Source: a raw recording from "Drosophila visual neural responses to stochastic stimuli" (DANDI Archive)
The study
The authors image neurons of the motion-detection circuit in the optic lobe of living fruit flies during visual stimulation, and alter ion channel expression in single cell types to ask how the timing of excitatory and inhibitory inputs sets the speed tuning of motion detection.

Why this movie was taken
It is one of many recordings of visual responses, here from a female control fly with no manipulation listed (Tm3_GC6f). Tm3 neurons, excitatory medulla inputs to the direction-selective T4 cells, carry GCaMP6f (brighter when calcium rises), imaged by two-photon at 930 nm. One grey fluorescence panel; no structures are labelled. The clip is an excerpt (raw frames 4425-5204 of 10105), 4 raw frames averaged per movie frame, about 0.31 s apart, 0 to 59.69 s, assuming 13 Hz (the series header says 3 Hz, taken as an error). Averaging hides fast changes. Light smoothing, fixed contrast, enlarged 2x; scale not recorded; the view may be rotated or mirrored. Frames appear already motion-corrected, so black margins or jumps may occur; bleaching is uncorrected. The stimulus shown during the clip is not stored; horizontal stripes or uniform flicker are probably stray stimulus light. The clip was not chosen for its content and may be uneventful.

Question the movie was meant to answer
Does calcium in Tm3 neurons of a control fly change during a visual stimulus session, and if so where and with what time course?

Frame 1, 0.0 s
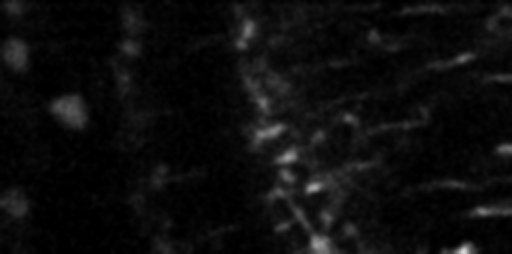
Tm3 neurons relay brightness increments through the fly's medulla. In other work, light hyperpolarizes the lamina neuron L1, relieving its glutamatergic inhibition of Tm3, so calcium rises; yet ON responses survive loss of the glutamate receptor from Tm3 alone, so other inhibition, including GABA, also helps (PMC6845231). Tm3 is cholinergic and excites T4 dendrites in layer M10 (PMC5435463). T4 compares excitatory and inhibitory inputs with different timing across neighbouring points in visual space, so the kinetics of Tm3 calcium help set which speeds it prefers. This control recording asks how that calcium behaves in an unmanipulated fly, though the stimulus itself is not stored.

The section probably runs along the Tm3 axis. Rounded, evenly filled profiles on one side look like cell bodies in the cortex. Next comes a faint, patchy band of arbors, a gap crossed by thin shafts, a brighter band of compact boutons or neurite swellings, and then thin processes running deeper. Because Tm3 receives L1 input in M1 and M5 and makes its medulla output in M9/10 (PMC6845231), the two bands may be M1 and M5, with the output layer near or beyond the far edge, but I cannot assign layers securely. One frame cannot separate high calcium from more indicator or more membrane in focus, so this is only a starting reference.

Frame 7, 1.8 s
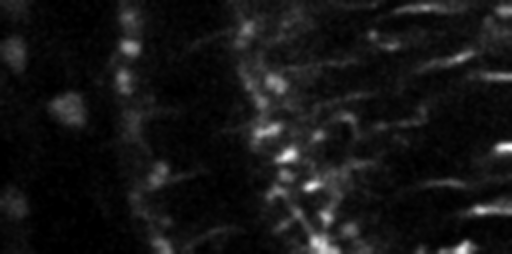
Calcium is probably rising across many Tm3 neurites at once, as expected if light-driven release from inhibition opens voltage-gated calcium channels, though no stimulus record confirms that. The patchy arbor band nearest the cell bodies strengthens slightly at 0.6 s, slips back by 1.2 s, then climbs through 1.5 s to more than twice its starting signal at 1.8 s, when dim stretches farther along the band fill in too. Several inner boutons and the processes running deeper gain about as much. The brightest inner boutons gain less, and the uppermost one hardly changes, so the response is uneven from the start.

The cell bodies stay near their starting level, which argues against a general gain in light or stray stimulus light. In fly neurons generally, the soma hangs off a thin neurite and often shows little of the arbor's calcium signal. A small focus shift could still contribute, but brightening across separate layers without obvious changes in shape favours calcium.

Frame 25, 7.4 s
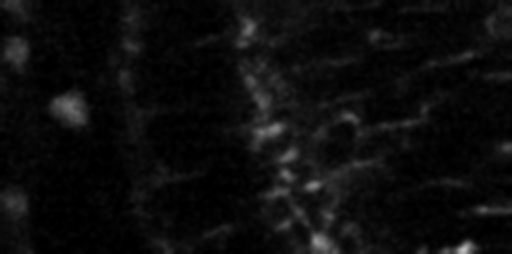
Tm3 calcium probably stays raised for about 5.5 s and then falls abruptly: arbors in both bands and the processes beyond them lose about two thirds of their signal between 6.5 and 7.4 s. Brief dips at 3.1 and 4.6 s recover within one frame, so the high phase fluctuates without collapsing. If inhibition has returned, calcium channels would close and pumps would clear the neurites; GCaMP6f can follow a fall this fast. Nearly every labelled stretch dims in place, and the faint boutons keep their positions, so this looks like calcium more than a change of depth. The uppermost inner bouton loses only about a quarter, continuing its weak response.

The cell bodies behave differently. They brighten slowly through the arbors' high phase, by about a third up to 6.8 s, and only begin to dim as the arbors fall. That rules out a simple loss of laser power. Somatic calcium may be building up slowly behind the arbors, although slow drift in depth could also brighten the cell bodies.

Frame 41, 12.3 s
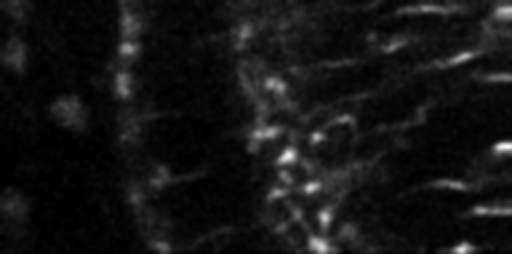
Tm3 calcium probably rises a second time, across all arbor layers, after a weak phase of about 4 s. The arbors show only a small bump near 9.5 s, then start to brighten at 11.4 s and have roughly doubled by 12.3 s, in the outer band, in several inner boutons and in the deeper processes. Renewed release from inhibition would open calcium channels in all these compartments together. The bouton pair, faint but still in place through the weak phase, is among the structures that strengthen. The shafts crossing between the bands follow slightly later than the varicosities.

A few short neurites dim instead, including one beside the bouton pair, so a small focus change or a local difference in response is possible. They are too few to account for the rise. The cell bodies dim gradually through the weak phase, losing about a third by 12.3 s, and have not yet turned upward. They trail the arbors, as slow clearance of somatic calcium would make them do, though drift is not excluded.

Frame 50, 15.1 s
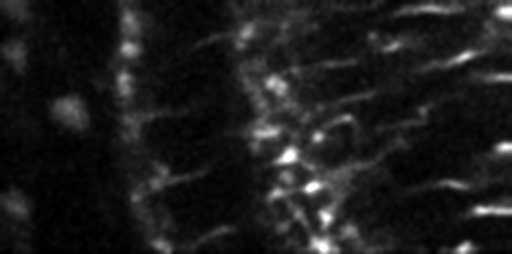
Tm3 calcium probably keeps climbing after the rise at 12.3 s. Outer-band varicosities and most inner boutons gain a further 40-50% by 15.1 s, interrupted by a brief dip at 13.8 s. Continued drive while inhibition is relieved would let calcium entry outrun clearance. The dip could be a small swing in visual drive, but it lasts about one frame and spans all layers, so slight movement is equally possible.

Thin shafts crossing the gap between the bands gain the most, roughly three quarters, and a diagonal neurite beyond the inner boutons becomes clearer. They are probably segments of the trunks joining each neuron's arbors, filling later than the varicosities. Cell bodies brighten too, by about half overall, having been at their dimmest when the arbors jumped. That order, varicosities first, then shafts, then somata, fits calcium spreading or building up more slowly away from the arbors. Slow depth drift could add to the gain in shafts and somata, but it would not easily raise both arbor bands equally.

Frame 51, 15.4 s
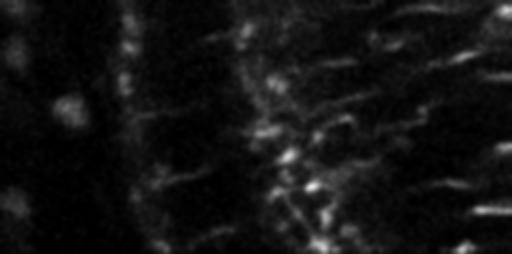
Tm3 neurites lose signal together within about 0.3 s, but calcium is probably only part of the cause. Outer-band varicosities and most inner boutons lose about 35-40%, and thin shafts about 30%. The cell bodies dim as well, by nearly a fifth, although they had been changing slowly until now. Somatic calcium is unlikely to fall that fast, so a shared cause such as a quick movement or a change in illumination probably dims the whole view.

The arbors lose about twice as much as the cell bodies, so some true fall in calcium may be added, for example if visual drive pauses and inhibition briefly returns. GCaMP6f can report a partial decline this quickly, and most boutons keep their places and outlines. With only one frame of decline, a brief dip cannot yet be told from a lasting fall.

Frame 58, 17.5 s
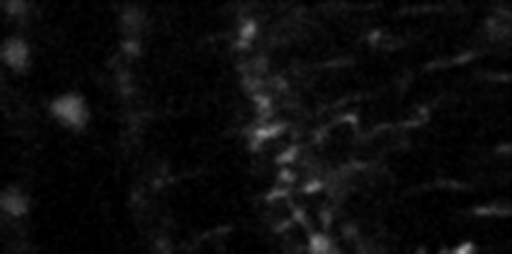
Tm3 calcium probably falls for a second time, abruptly and in every arbor layer. The dip at 15.4 s was brief: after one more weak frame the arbors recover by 16.0 s and match their earlier peak at 16.3 s. They then lose about 60% of their signal within 0.6 s, and by 17.5 s the outer band and the shafts crossing to the inner band have almost faded. Returning inhibition would close calcium channels, and the drop is about as fast as GCaMP6f and this frame averaging can show, so visual drive probably ends suddenly.

Almost every labelled stretch dims in place, including the strongest boutons and the bouton pair, so depth movement is not needed to explain it. The uppermost and elongated inner boutons lose less, as they did at 7.4 s. The cell bodies share the brief dip and rebound, which suggests movement or illumination for part of it, but they hold most of their signal while the arbors collapse. This fall comes about 9.6 s after the previous one.

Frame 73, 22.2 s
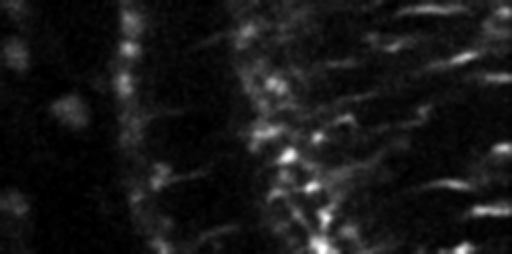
Calcium has probably risen again across Tm3 arbors, and the case for a stimulus response is now strong. The arbors stay weak from 17.5 to 21.5 s with only small fluctuations, then within about 0.6 s outer-band varicosities, many inner boutons and the deeper processes brighten together, most of them more than twofold. The boutons that jump were already faintly present in place, including an upper pair in the inner band. The cell bodies dim before this jump and barely change during it, which argues against a laser or depth step as its main cause.

The rises centred near 1.5, 11.7 and now 21.8 s, separated by falls near 7.0 and 16.6 s, suggest a cycle of about 10 s, roughly 5 s high and 5 s low. A stimulus that alternates with a blank or dark period, relieving and restoring inhibition, would explain this. The response is uneven: the uppermost inner bouton and an elongated one gain only about half, perhaps reflecting local calcium entry, indicator level or other neurons' receptive fields.

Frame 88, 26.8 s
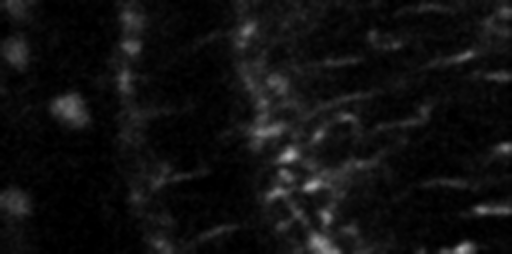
Tm3 calcium probably stays raised for nearly 5 s and then falls across all arbor layers, supporting the 10 s cycle proposed at 22.2 s. The arbors stay bright until 26.5 s, apart from short dips near 24 and 26.2 s; by 26.8 s both bands and many deeper processes have lost about 40%. The boutons keep their places and outlines, including the brightest one and the pair above it, as expected if calcium clears from neurites that remain in focus. The end of the stimulus would restore inhibition, close calcium channels and let pumps clear the arbors.

The elongated bouton, the uppermost one and the thin shafts dim too, but only by about 20-30%. Calcium entry may be concentrated at the other boutons, with shafts following more slowly. Cell bodies brighten in the first seconds of this bright phase and then stay level through the fall, so somatic signal again builds up late and outlasts the arbors. Slow somatic calcium would do this, and slow depth drift could add to it.

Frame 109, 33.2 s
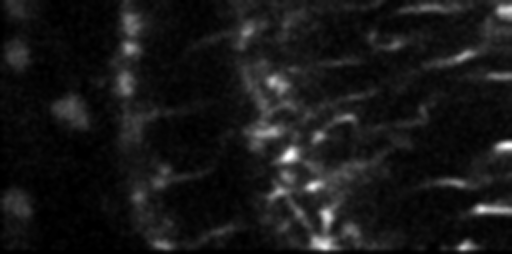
Tm3 calcium probably rises again close to when the 10 s cycle predicts, strengthening the case for a repeating stimulus-driven response. The fall seen at 26.8 s deepens by 27.7 s, and the arbors stay weak until about 31.4 s. By 32.0 s outer-band varicosities, many inner boutons and the deeper processes are much brighter, and most remain so at 33.2 s. Repeated stimulation would do this by releasing Tm3 from inhibition. The cell bodies dim through the weak phase and show no sharp rise with the jump, so a laser step is unlikely; they have begun to recover by 33.2 s.

The unevenness repeats too: the uppermost inner bouton, the elongated one and the small one below the brightest bouton gain far less than their neighbours. This may reflect lasting differences in calcium entry or indicator level. Thin shafts leaving the outer band lag the varicosities by a few tenths of a second and are bright by 32.6 s. That is before a correction margin reveals slight brain movement at 33.2 s, so a slower calcium rise in the shafts is plausible.

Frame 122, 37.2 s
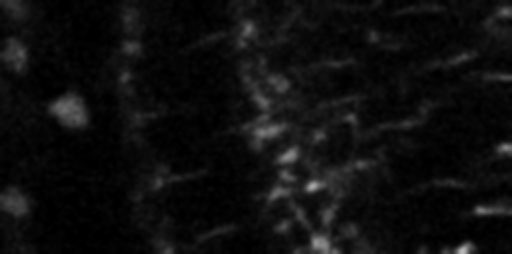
Tm3 calcium probably falls on schedule, completing a fourth high phase of about 5 s and further supporting a stimulus-driven 10 s cycle. The arbors fluctuate and then climb gently to their peak near 36.3 s, so calcium entry is sustained instead of giving one brief transient. At 36.6 s the outer band has lost about a third and most inner boutons about a quarter; by 37.2 s both bands and many deeper processes are dim. Renewed inhibition at the end of the stimulus would close calcium channels, leaving pumps to clear the neurites. The brightest inner bouton and the pair above it fade in place, as they did at 26.8 s.

The thin shafts lose about half, slightly later than the outer band, and the uppermost inner bouton loses about a third, so they take part in the fall to a smaller degree. The cell bodies brighten gradually from about 34 s, peak as the arbors start to drop, and have dimmed only slightly by 37.2 s. Somatic calcium that accumulates and clears slowly would explain this lag, though depth drift could contribute.

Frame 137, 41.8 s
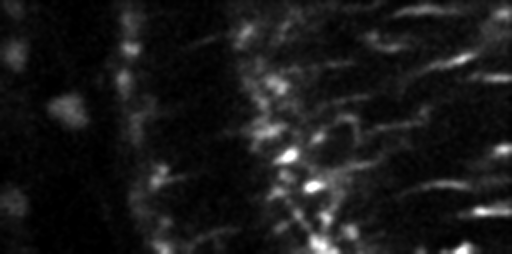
Tm3 calcium probably rises for a fifth time, right when the cycle predicts, so entrainment to a repeating stimulus is now the best explanation. The arbors keep dimming briefly after 37.2 s, and the outer band is weakest between 39.4 and 40.0 s. Some inner boutons recover slightly from 40.3 s; then outer-band varicosities, the brightest inner boutons and deeper processes jump together between 41.2 and 41.8 s. The last four rises are spaced 10.0 s apart to within about 0.1 s, far more regular than expected from random brain movement.

The rise takes under 0.6 s to more than double the signal, while the preceding fall took about 1.2 s. Release from inhibition could open calcium channels abruptly, whereas pumps and GCaMP6f unbinding would slow the decline.

The uppermost inner bouton again changes little, and the elongated and small ones gain only about a third, so a weak response looks like a stable local property. The cell bodies dim gradually until the jump, but this time the largest one brightens by over a third with it, which suggests that movement begins to add to the calcium rise.

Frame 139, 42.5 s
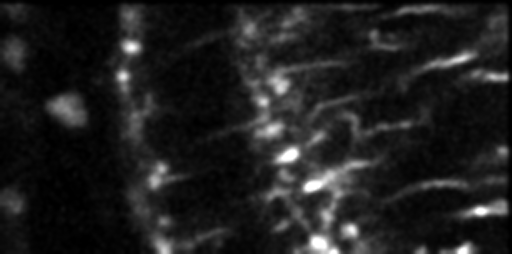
Tm3 calcium probably stays in its high phase, while a shift of the brain brings different stretches of neurite into focus and inflates the signal. The inner boutons gain a further 10-25%, the outer-band varicosities about 60%, and the largest cell body over 40%, all within 0.6 s. Somata had never risen this quickly, so most of the extra gain is unlikely to be calcium.

The pattern of labelled neurites changes too, unlike in the first four bright phases, which looked almost identical. Two outer-band varicosities become more compact. A neurite joined to one of the brightest inner boutons fills in by 42.2 s and strengthens by 42.5 s, a shaft crossing toward the inner band becomes continuous, and other fine processes lengthen. A deep spot at the edge of the view fades meanwhile, and correction margins show the brain has moved. This bright level therefore cannot be compared with earlier ones as a response size.

The newly visible continuity suggests that this bouton is a swelling along a Tm3 process, not an isolated ending.

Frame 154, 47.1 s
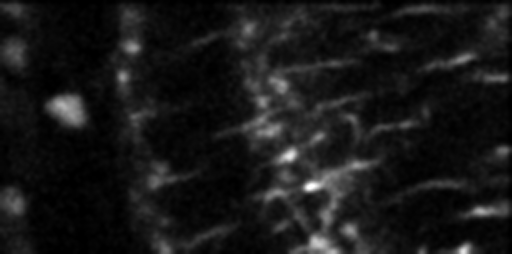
Tm3 calcium probably falls for the fifth time, about 10 s after the previous drop, so both rises and falls now fit a repeating stimulus cycle. The arbors hold a plateau of more than 4 s, as if calcium entry balances clearance while inhibition is relieved. That plateau is nearly half as bright again as the earlier ones, but the shifted view at 42.5 s persists, so stronger calcium cannot be claimed. The arbors hold until 46.5 s; the outer band then weakens at 46.8 s, and by 47.1 s both bands and many deeper processes have lost about 30-50%. The boutons dim in place without swapping structures, as expected if calcium channels close and pumps clear the neurites.

The thin shafts and the neurite joined to the bright inner bouton dim by only about 20-30%, so they fall less or later than most varicosities. The largest cell body brightens until about 45 s, then stays bright and slips only slightly by 47.1 s. A lagging somatic calcium signal and the shift in depth probably both contribute.

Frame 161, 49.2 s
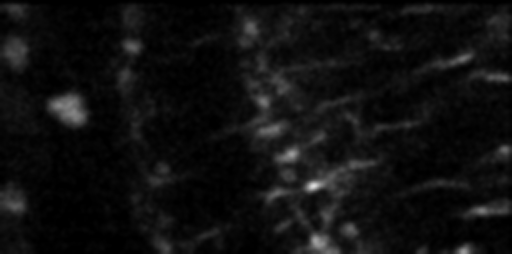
Tm3 calcium probably keeps falling toward its low phase, with a tail of about 2 s, longer than after the earlier drops. The decline is not smooth: the two brightest inner boutons recover slightly at 47.4 s, then fade in place, most clearly between 48.6 and 49.2 s. Outer-band varicosities fade over the same period. Slow calcium clearance, or excitatory drive that wanes gradually as inhibition returns, would lengthen the decline beyond GCaMP6f's own decay.

The shafts, which fell less at 47.1 s, now lose about half or more, including those crossing between the bands and part of the neurite joined to the brightest bouton. Shaft calcium may therefore follow that of the varicosities. However, the cell bodies also dim, by about a fifth, and the view is still the shifted one, so a gradual return in depth could darken everything together. Deeper processes fade as well. This tail is therefore a poor measure of Tm3 calcium clearance.

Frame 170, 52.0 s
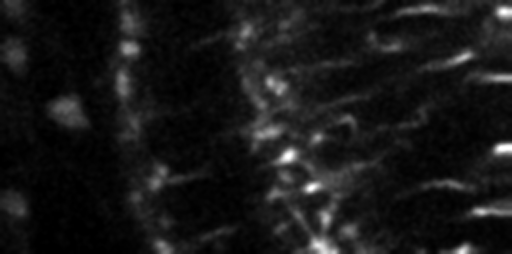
Tm3 calcium probably rises again about 10 s after the 41.8 s jump, so the stimulus-driven cycle holds for another period. The arbors reach their low point near 50.2 s, recover a little by 50.5 s, then brighten strongly between 51.1 and 52.0 s across outer-band varicosities, inner boutons and many deeper processes. Release from inhibition would open calcium channels across these layers together. The cell bodies lose about a fifth by 50.2 s and then stay level through the jump, so stronger illumination cannot explain the rise, although their dimming alongside the arbors suggests movement deepened the preceding low.

The uppermost inner bouton again gains least, but the elongated one clearly brightens from 51.1 s.

The neurite joined to a bright inner bouton brightens only modestly and looks diffuse, at less than half its strength in the previous bright phase, while the bouton itself strengthens. The bright pattern once more resembles that of the earlier cycles, so the brain has probably returned near its former depth, which also helps explain the long fading seen at 49.2 s.

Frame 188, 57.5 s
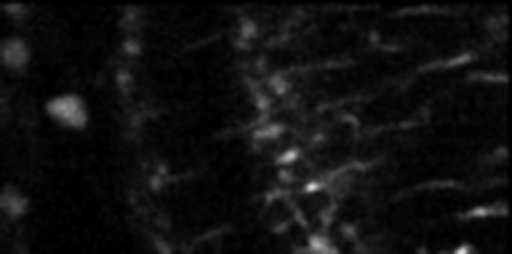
Tm3 calcium probably falls for the sixth time, about 10 s after the 47.1 s drop, which again fits a repeating stimulus cycle. The arbors stay bright for about 5 s, with modest fluctuations. Outer-band varicosities have weakened slightly by 56.6 s while the strongest inner boutons hold; by 57.5 s both bands and most deeper processes are dim. The outer band also led slightly at 36.6 and 46.8 s. Its calcium may fall a little earlier when inhibition returns, but the lead is at most about one frame, so it is weak evidence.

The cell bodies brighten from about 53.8 s, peak at 56.9 s as the arbors start to fall, and are still bright at 57.5 s. They again lag the arbors, as a slow somatic calcium signal would, although margins by 56.6 s show that movement adds to it. A deep process that nearly vanishes lies at the cropped edge and had already faded alone at 53.8 s, so it is a poor calcium gauge. The neurite joined to a bright inner bouton dims with that bouton but stays continuous, and the uppermost inner bouton falls least.

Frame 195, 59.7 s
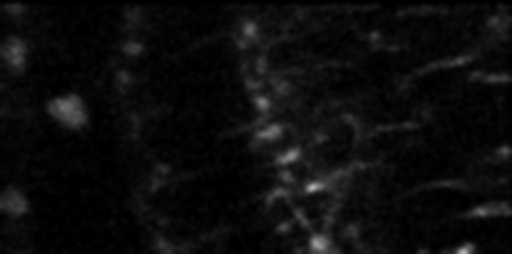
Tm3 calcium probably settles into its low phase, with a much shorter tail than after the 47.1 s drop. The brightest inner boutons fade in place until about 58.5 s, then regain a little by 59.4 s, while the outer band stays dim and its lower varicosities weaken further. This patchy recovery is not another layer-wide rise, which would be due near 62 s, after the clip ends. It could reflect residual calcium entry in a few places, or focus. The cell bodies lose about a fifth, mostly by 58.2 s, roughly a second after the arbors fell.

Across the minute, six rises and six falls recur every 10 s, strongest in the arbors. The cell bodies follow with a smaller, slower change that builds during each bright phase and fades after it. A repeating stimulus that relieves and restores inhibition of Tm3 explains this best. Without a stimulus record the drive remains inferred, L1's part rests on other work, and the shift in depth near 42-51 s leaves the fifth response's size uncertain.

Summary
Tm3 neurons carry brightness increments from the outer medulla to T4. In other work, light relieves their inhibition by L1, calcium rises, and acetylcholine excites T4; other inhibition, including GABA, also shapes the ON response (PMC6845231). Here the Tm3 arbors alternate between dim and bright states every 10.0 s. Rises across both arbor bands and many deeper processes are half complete at 1.5, 11.7, 21.8, 31.7, 41.7 and 51.6 s, the bright state lasts about 5 s, and falls are half complete at 7.0, 16.6, 26.7, 36.9, 47.0 and 57.1 s. Most rises and falls take about 1-2 s at this sampling, and almost every labelled neurite changes in place.

The cell bodies follow with a smaller, slower change that lags the arbors by about 1 s. The bright pattern is almost identical in the first four cycles, so depth movement explains little of them. A real shift brings other neurites into focus from about 42 to 51 s and inflates the fifth response. Calcium driven by a repeating stimulus therefore probably explains the cycle. L1's role is inferred from other work.

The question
Yes for the calcium change, though its link to the stimulus is inferred. GCaMP6f signal roughly triples in the outer varicosities, doubles to triples in many inner boutons, rises in deeper processes and shafts, and changes least in the uppermost inner bouton. The outer band is faint at 0.0 s, strong at 15.1 and 33.2 s, weaker at 47.1 s and nearly gone at 59.7 s. The in-place rise at 22.2 s and falls at 7.4, 17.5 and 26.8 s are good evidence for calcium. Three other control recordings from this dataset, one of this fly and two of other flies, show the same cycle of about 10 s, which points to the stimulus schedule instead of this fly's movements.

Stimulus locking cannot be shown directly without a stimulus record. Amplitude and decay in the fifth cycle are unreliable, averaging hides fast kinetics, and the 10 s period depends on the assumed 13 Hz rate.

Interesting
1. Cell bodies brighten slowly during each bright phase, peak near its end and dim afterwards. Somatic calcium may accumulate and clear slowly behind the arbors, or slow depth drift may recur with the cycle. Slow somatic calcium is likelier in the early cycles (moderate confidence), with a depth shift adding to the fifth. A calcium-insensitive red marker in Tm3, with volumetric imaging, would separate them.

2. The bright phase lasts about 5 s with fluctuations. Tm3 responses to 5 s light flashes are transient in other work (PMC6845231), so each plateau probably reflects a continuing moving, flickering or random stimulus instead of one light step. Confidence is moderate. Aligning traces to recorded stimuli and comparing steps with flicker would test this.

3. Outer varicosities weaken slightly before the strongest inner boutons near 36.6, 46.8 and 56.6 s, by at most about one frame, and thin shafts follow later. The uppermost inner bouton repeatedly changes least. Tm3 compartments could differ in calcium entry or clearance, or these could belong to cells viewing different points. Confidence is low for the timing and moderate for the uneven amplitude. Labelling single Tm3 cells, mapping receptive fields and imaging faster would help.

